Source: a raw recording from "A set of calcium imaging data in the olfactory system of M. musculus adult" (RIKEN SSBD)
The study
Two-photon GCaMP imaging of the living adult mouse olfactory system, from sensory neurons to mitral/tufted cells, comparing activity during nasal airflow and during odors at several dilutions.

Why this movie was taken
It is one trial of a concentration series that also includes blanks and acetophenone mixtures. The mouse is tracheotomized and artificially sniffed, one cycle per 0.6 s (inferred). The odor is a mixture containing guaiacol, 1:100 (inferred from the file label; proportions unknown). GCaMP3 reports calcium in mitral/tufted cells of the olfactory bulb, inferred to be dendrites in glomeruli; no structure is labelled. Both panels show the same 509 x 24 µm strip, 0.66 µm per displayed pixel. Top: fluorescence, gray, lightly smoothed. Bottom: dF/F against the mean of 48-53 s, 4 µm blur: black no change, red +30%, yellow +80%, white +150% or more, blue -25%, cyan -50%. Detector offset was not subtracted, and motion and bleaching were not corrected. The 207 frames, 0.106 s apart, each average 3 scans and cover 48.0-69.8 s of a 73 s recording. Stimulus times were not recorded; onset near 55 s is inferred. The trial was not chosen for its content and may be uneventful.

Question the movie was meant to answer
Does calcium along this strip change around the time of the odor, where, in which direction and with what time course?

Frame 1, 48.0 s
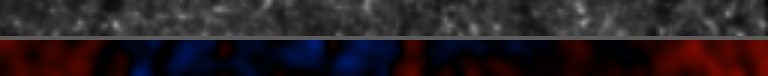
Mitral and tufted cells, the output neurons of the olfactory bulb, are being followed here through GCaMP3, most likely in the dendritic tufts they send into glomeruli. Each glomerulus gathers axons from sensory neurons that share one odorant receptor. Those axons release glutamate onto the tufts, while periglomerular and granule cells inhibit the output neurons, so an odor can raise calcium in one glomerulus and lower it in another. Airflow alone also matters: in other work, sensory neurons respond to nasal pressure, so the bulb can follow each sniff without odor (PMC8007577). Artificial sniffing fixes that rhythm at about 0.6 s, and the guaiacol mixture, expected near 55 s, tests what odor adds.

For now the tissue is in its pre-odor state. The fine, grainy fluorescence fits a dense neuropil of dendrites, with no glomerular border I can identify. Calcium is slightly uneven: the two ends of the strip sit only about 6% and 10% above their own baseline mean, while the middle is at or a few percent below it. This could be glomeruli caught at different phases of the sniff cycle, or spontaneous activity, but slight tissue movement or noise could do the same. One frame cannot separate these; a repeat every sniff would favour airflow-driven activity.

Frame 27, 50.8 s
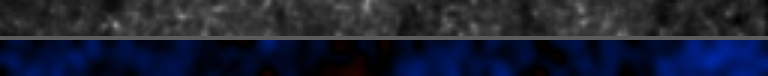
Before the odor is expected, mitral and tufted cell calcium is rising and falling along the strip, in time with the artificial sniffs. The 48.0 s pattern, with both ends high and much of the middle low, returns at 49.8 s, three 0.6 s cycles later. Between them, calcium dips almost everywhere, then rises broadly at 49.4 s, most in the middle. The current dip, deepest in one end region, resembles that at 49.0 s, again three cycles earlier. The swings are small, about 7–10% to either side of baseline in most of the strip.

Folded onto the 0.6 s cycle, that end region rises about 0.10–0.15 s before the middle and the opposite end by a little less, so these dendrites follow airflow at different phases. Different sensory input or local inhibition could set that delay. The leading end region repeatedly changes as a block with a sharp edge, so a glomerular border now looks likely there. The fine structures stay in place, arguing against sideways drift, but sniff-locked movement in depth remains possible. Nothing here suggests an odor response: a blank trial of the same strip shows the same rhythm, with the same end leading.

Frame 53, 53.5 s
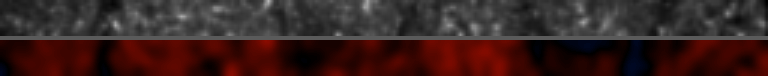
Mitral and tufted cells are still following the airflow rhythm: the broad calcium rise now, about 5–13% above baseline along most of the strip, matches the one at 51.7 s, three sniffs earlier. The dips at 50.8 and 52.6 s, also three cycles apart, match too. This rise is therefore part of the rhythm, not an early odor response.

The dendrites in one end region keep their lead. They are already up at 52.1 s while the middle is low, and have fallen back by 51.2 and 53.1 s, late in the cycle, while the middle is still raised or near baseline. A zone about 80 µm wide beside that end hardly joins in, swinging only about 3% to either side of baseline while its neighbours swing 10%, possibly because it receives little airflow-driven sensory input or more local inhibition.

This contrast also bears on movement. The weakly modulated zone contains bright dendrites, so a shift of the whole tissue in depth would be expected to change its brightness too. Airflow-driven calcium is therefore the better reading, although some sniff-linked movement could still add to the swings.

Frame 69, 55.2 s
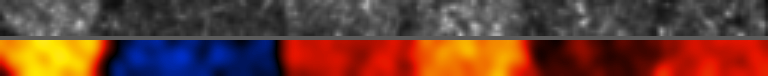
Mitral and tufted cells have now very probably begun responding to the odor, in several glomeruli at once and in opposite directions. At 54.9 s calcium was still near baseline, within the airflow rhythm. Within 0.3 s, the dendrites at the end opposite the early-rising one reach about +75% and a block in the middle about +55%, well beyond any earlier sniff peak. Two others, a second middle block and the early-rising end, reach about +25%. Probably the first odorized sniff drives receptors feeding these glomeruli to different degrees. The smaller rises are less secure, because in a blank trial calcium also jumps by up to about 20% at 55.2–55.4 s, most likely from the change in airflow.

Between two excited blocks, calcium falls about 11% below baseline, near the bottom of its usual rhythm. Weak inhibition from neighbouring glomeruli or a loss of airflow-driven input could begin this way, but the fall is still too small to separate from the rhythm. The zone beside the early-rising end barely responds.

Sharp borders enclose blocks about 75–115 µm wide, near the median mouse glomerular diameter of 78 µm measured in other work (PMC12686850), so the strip probably crosses about six. Movement in depth would hardly produce such block-by-block differences, but one frame cannot show whether the response lasts.

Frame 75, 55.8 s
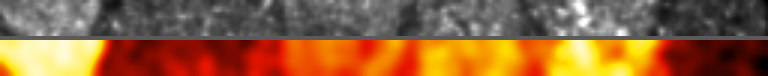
The odor response is now unfolding with different timing in different glomeruli. Mitral and tufted cell dendrites in the excited end glomerulus climb to about +135% and hold near +125%, while the two excited middle blocks rise more modestly: the one between the suppressed block and the other reaches about +50%, and the one beside the quiet zone peaks at about +80% at 55.5 s and is already easing. Only about one sniff has passed, so it is too early to say whether these outputs still follow the airflow rhythm.

The zone beside the early-rising end was delayed: near baseline until 55.6 s, it reaches about +85% within 0.2 s. Its bright dendritic spots brighten in place, which favours real calcium entry over drift. It probably fires on the second odorized sniff, one 0.6 s cycle after the first responders, when weaker input has accumulated or inhibition has lifted.

The suppressed block settles at about –15% until 55.6 s, which the blank trial does not show at this time, then swings to about +20%, perhaps through release from inhibition or late excitation. Meanwhile the early-rising end falls from about +34% to +10%. Its fall begins together with, or just before, its neighbour's burst, and the blank also falls after its airflow-linked jump, so inhibition by that neighbour is not needed to explain it.

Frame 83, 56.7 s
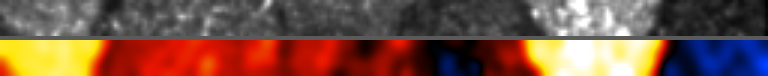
The odor response is now concentrating into fewer glomeruli. Mitral and tufted cells in the late-starting glomerulus keep strengthening, and they do so sniff by sniff: about +125% at 56.0 s, +97% at 56.25 s and +140% at 56.6 s, with the brightest dendrites beyond +150%. The excited middle block beside it drops from about +80% at 55.5 s to near baseline, and the early-rising end sinks to about –12% and stays there. Both decline smoothly while the glomerulus between them rises and falls, so its inhibition alone fits poorly. Fading receptor input is a strong alternative, even below baseline, because the baseline itself includes airflow-driven activity. In other work, suppressed mitral/tufted calcium nearly always came with reduced glutamate input, giving little evidence for lateral inhibition (PMC8059884). The opposite end glomerulus sags to about +100%.

The airflow rhythm persists beneath the response. The other middle block dips to about +24% near 56.1 s and rebounds to +44% at 56.4 s. The formerly suppressed block returns to about +5% at 56.1–56.3 s, then reaches about +45% at 56.5 s. This second rise comes one sniff after the first, which suggests growing sniff-timed excitation rather than a single release from inhibition.

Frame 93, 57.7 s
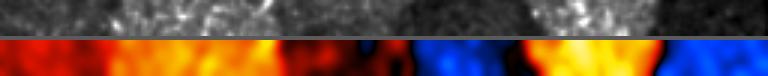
The odor response is turning over: mitral and tufted cells in the first strong glomerulus are losing their drive while others fire sniff by sniff. Calcium in that end glomerulus falls from about +100% to +25%, pausing near +65% at 57.0–57.3 s, so a trace of the sniff remains on a steep decline. Receptor adaptation, presynaptic inhibition of sensory axons, or fading odor could each do this.

The block beside it, the one first suppressed by the odor, does the reverse. Its calcium dips near 56.8 and 57.4 s and rebounds near 57.1 and 57.7 s, both times to almost +60%, so excitation now arrives there with every sniff. The next middle block, excited from the start, also pulses, but its peaks shrink from about +30% at 57.0 s to +20% at 57.5 s.

The late-starting glomerulus pulses more strongly than either, falling to about +80% at 57.0 s, rising to +120% at 57.2 s and dropping to +65% at 57.6 s before recovering. Both its neighbours nevertheless sink steadily, to about –16 and –24%, without following these pulses. Inhibition simply tracking this glomerulus would have waxed and waned with it, so weakened sensory input or a more lasting, wider inhibition fits better.

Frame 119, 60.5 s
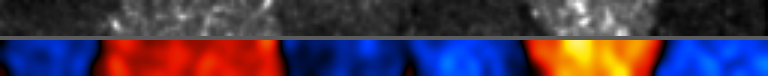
The odor response is settling into two strongly driven glomeruli, while the other four end below baseline. Mitral and tufted cells in the first strong glomerulus complete their decline, sliding from about +30% through baseline near 59.0 s to about –16%. Odor is probably still present, since other glomeruli remain driven, so receptor adaptation or growing inhibition fits better than odor clearance. The middle block that was excited from the start also sinks, from about +10% to –12%, but it keeps pulsing on the way down, with small rises near 58.2, 58.8, 59.3 and 60.0 s. Sensory drive still reaches it with each sniff while its overall activity falls.

The two active glomeruli keep different time. The initially suppressed one peaks near 57.7, 58.3, 58.9, 59.5 and 60.1 s, each time at about +60%, and falls to about +25–35% in between. The late-starting one also pulses on every sniff, between about +50% and +90–100%, but peaks about 0.2 s later, a third of a cycle. Different receptors may respond at different points of the sniff, or local circuits may delay its tufts.

The two glomeruli flanking the late starter deepen to about –25% and lose any visible rhythm. Baseline included airflow-driven activity, so lost sensory drive as well as inhibition could take them there.

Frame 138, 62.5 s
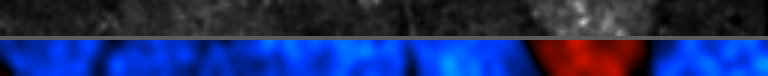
The odor drive is probably ending. Mitral and tufted cells in the initially suppressed glomerulus fire one last strong sniff, reaching about +60% at 60.7 s, then collapse to about –10% by 61.5 s and –18% by 62.2 s. The rebounds expected near 61.3 and 61.9 s do not come. An abrupt stop after a strong sniff fits odor leaving the nose better than gradual adaptation. A blank trial supports this timing: its airflow rhythm shifts phase at about 61.2 s, as it did near 55.1 s, probably when the air path switches back.

The late-starting glomerulus outlasts it and still pulses with each sniff, with peaks of about +80, +64 and +44% at 60.9, 61.5 and 62.1 s and troughs sinking to +17%. Its receptors may be sensitive enough to respond to residual odor, or its circuit may keep amplifying airflow-driven input.

The other glomeruli do not recover: the middle block that was excited from the start makes its last small pulse at 60.6 s and sinks to about –26%, and no airflow rhythm returns in any of the five silent ones. Adapted sensory axons or lingering inhibition could hold output down. Bleaching cannot account for it, because the blank falls by no more than about 6%.

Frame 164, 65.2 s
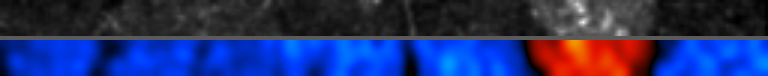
Only the late-starting glomerulus still responds, and airflow is probably what keeps driving it. Mitral and tufted cell calcium there rises on every 0.6 s sniff, peaking between about +35 and +45% at 62.7, 63.2, 63.9, 64.5 and 65.0 s and falling each time to about +15–20%; it is on its way down again now. Self-sustained tuft excitation alone would not wax and wane in step with the sniffs. Residual odor, or sensitized airflow input, could supply each pulse.

Its fine dendritic spots brighten in place while its neighbours stay flat, so depth movement is an unlikely cause.

The other glomeruli remain about 18–29% below baseline, and four of them have almost no rhythm: the 7–10% swings they showed before the odor have shrunk below 1%. This is more than a dimming. It says these dendrites have stopped receiving, or stopped responding to, the airflow drive, as adapted sensory axons or prolonged inhibition would cause. In a blank trial the same glomeruli keep a clear rhythm at this time and dim by no more than about 6%, so bleaching does not explain the loss.

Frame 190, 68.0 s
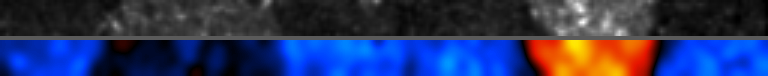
One suppressed glomerulus is regaining its airflow response: the one that was suppressed at odor onset and stopped firing after 60.7 s. Mitral and tufted cell calcium there climbs over about 3 s, from about –20% to near baseline, and it does so in sniff-timed steps, peaking at about –8, –3 and –2% near 66.7, 67.3 and 67.9 s and slipping back to about –12 to –15% in between. Recovering sensory axons or fading inhibition could restore this drive; the other silent glomeruli stay 20–30% down and flat, so either would be local to this glomerulus.

The late-starting glomerulus still pulses once per sniff, reaching about +50% at 65.7 and 68.0 s and about +45% between, with troughs near +20–25%. It peaks about 0.15 s after the recovering one, so its later timing within the sniff persists. Its pulses do not fade as expected if quickly dwindling residual odor alone supplied them. Slowly cleared odor acting on recovering receptors, or sensitized airflow input, would fit better.

This block-by-block recovery also argues against bleaching or a shift in depth as the main cause of the low values, because neither would reverse in a single glomerulus.

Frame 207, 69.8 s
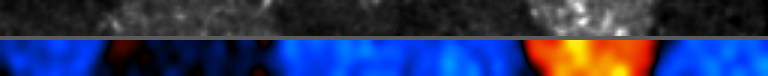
The mitral and tufted cells of the late-starting glomerulus remain locked to airflow. Their calcium peaks at about +50–55% near 68.0, 68.6, 69.3 and 69.8 s and falls to about +25–30% in between, one pulse per 0.6 s sniff. Their swing, about 14% to either side of the mean, is several times the roughly 3% they showed before the odor, and it does not shrink, so this glomerulus has an enhanced sniff response that outlasts the probable odor drive by some 8 s. Sensitized sensory or tuft responses would explain that, but slowly clearing odor is still possible. Troughs stay above baseline, from either slow GCaMP3 decay or continuous drive.

The recovering glomerulus has regained its rhythm more than its level: it swings between about –11% and baseline on each sniff, close to its pre-odor modulation, while its mean stays about 6% down. It still peaks slightly before the late starter, at 69.1 and 69.7 s, so the two keep their order within the sniff.

The other glomeruli stay 20–30% down with essentially no rhythm. Whatever restores drive therefore acts glomerulus by glomerulus. A blank trial dims by only a few percent, so bleaching contributes little.

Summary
Mitral and tufted cells relay odor signals from glomeruli, where sensory axons excite them and interneurons inhibit them. From 48 to 54.9 s, their calcium swung by up to about 10% with the 0.6 s sniffs, earliest at one end. By 55.2 s two of about six glomeruli had risen sharply, two more had risen by about 25%, and one was sinking toward –15%, very probably at odor onset. A glomerulus beside the early-rising end joined at 55.7 s, one sniff later, and reached about +140% by 56.6 s, while both its neighbours sank.

The first strong end glomerulus declined below baseline by 59–60.5 s. The initially suppressed one became excited on every sniff, reached about +60% until 60.7 s, collapsed, then recovered its airflow rhythm by 68 s. The late starter pulsed on every sniff throughout, about 0.2 s after the initially suppressed one, and was still reaching about +55% at 69.8 s. The other four glomeruli ended 20–30% down and lost their airflow rhythm altogether.

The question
Yes: calcium changes glomerulus by glomerulus, in both directions. At 48.0 s the pattern is weak and part of the airflow rhythm. At 55.2 s, sharply bordered blocks rise 25–75% and one is about 11% below baseline. At 57.7 s, the late starter and the initially suppressed block dominate. At 62.5 s all but the late starter are below baseline, and at 69.8 s only the late starter remains high. Time courses range from early and declining to delayed and persistent. A blank trial of the same strip shows only the airflow rhythm, a jump of about 20% near 55.2 s and a fall of at most about 6% later, so the large changes need odor and the late decreases are not mainly bleaching. They are not specific to guaiacol, however: an acetophenone mixture at 1:100 gives nearly the same pattern, including the initial suppression and the late starter. No valve record exists.

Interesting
1. One glomerulus switches from suppression (about –15% by 55.5 s) to sniff-driven excitation (+60% at 57.7 s). Fast inhibition, or a brief loss of airflow-driven input, may precede slower receptor input. I am confident of the reversal, but unsure of its cause. Sniff-aligned repeats, with sensory-axon or glutamate imaging and local GABA blockers, could separate input from inhibition.

2. The late starter pulses steadily some 8 s after the odor probably ended, with several times its pre-odor swing. Its airflow response may be sensitized, or odor may linger. With an acetophenone mixture at 1:900 its late pulses fade by about 68 s while those of the first strong glomerulus return and grow, as a clearing residue sensed by receptors of different sensitivity might produce. A photoionization detector would track odor, and switching to clean tubing would test the drive.

3. The first strong glomerulus passes from about +135% to below baseline while others remain active, and both flanks of the late starter fall silent too. The flanks do not follow the late starter's pulses, and with the weaker late starter of the 1:900 acetophenone trial they still fall below baseline, so its lateral inhibition is unlikely to be the main cause. In other work, suppressed mitral/tufted calcium usually came with reduced glutamate input (PMC8059884), and habituation after long odor exposure lay in the sensory neurons (PMC4585128). Imaging sensory axons and mitral/tufted cells together would distinguish adaptation from inhibition.

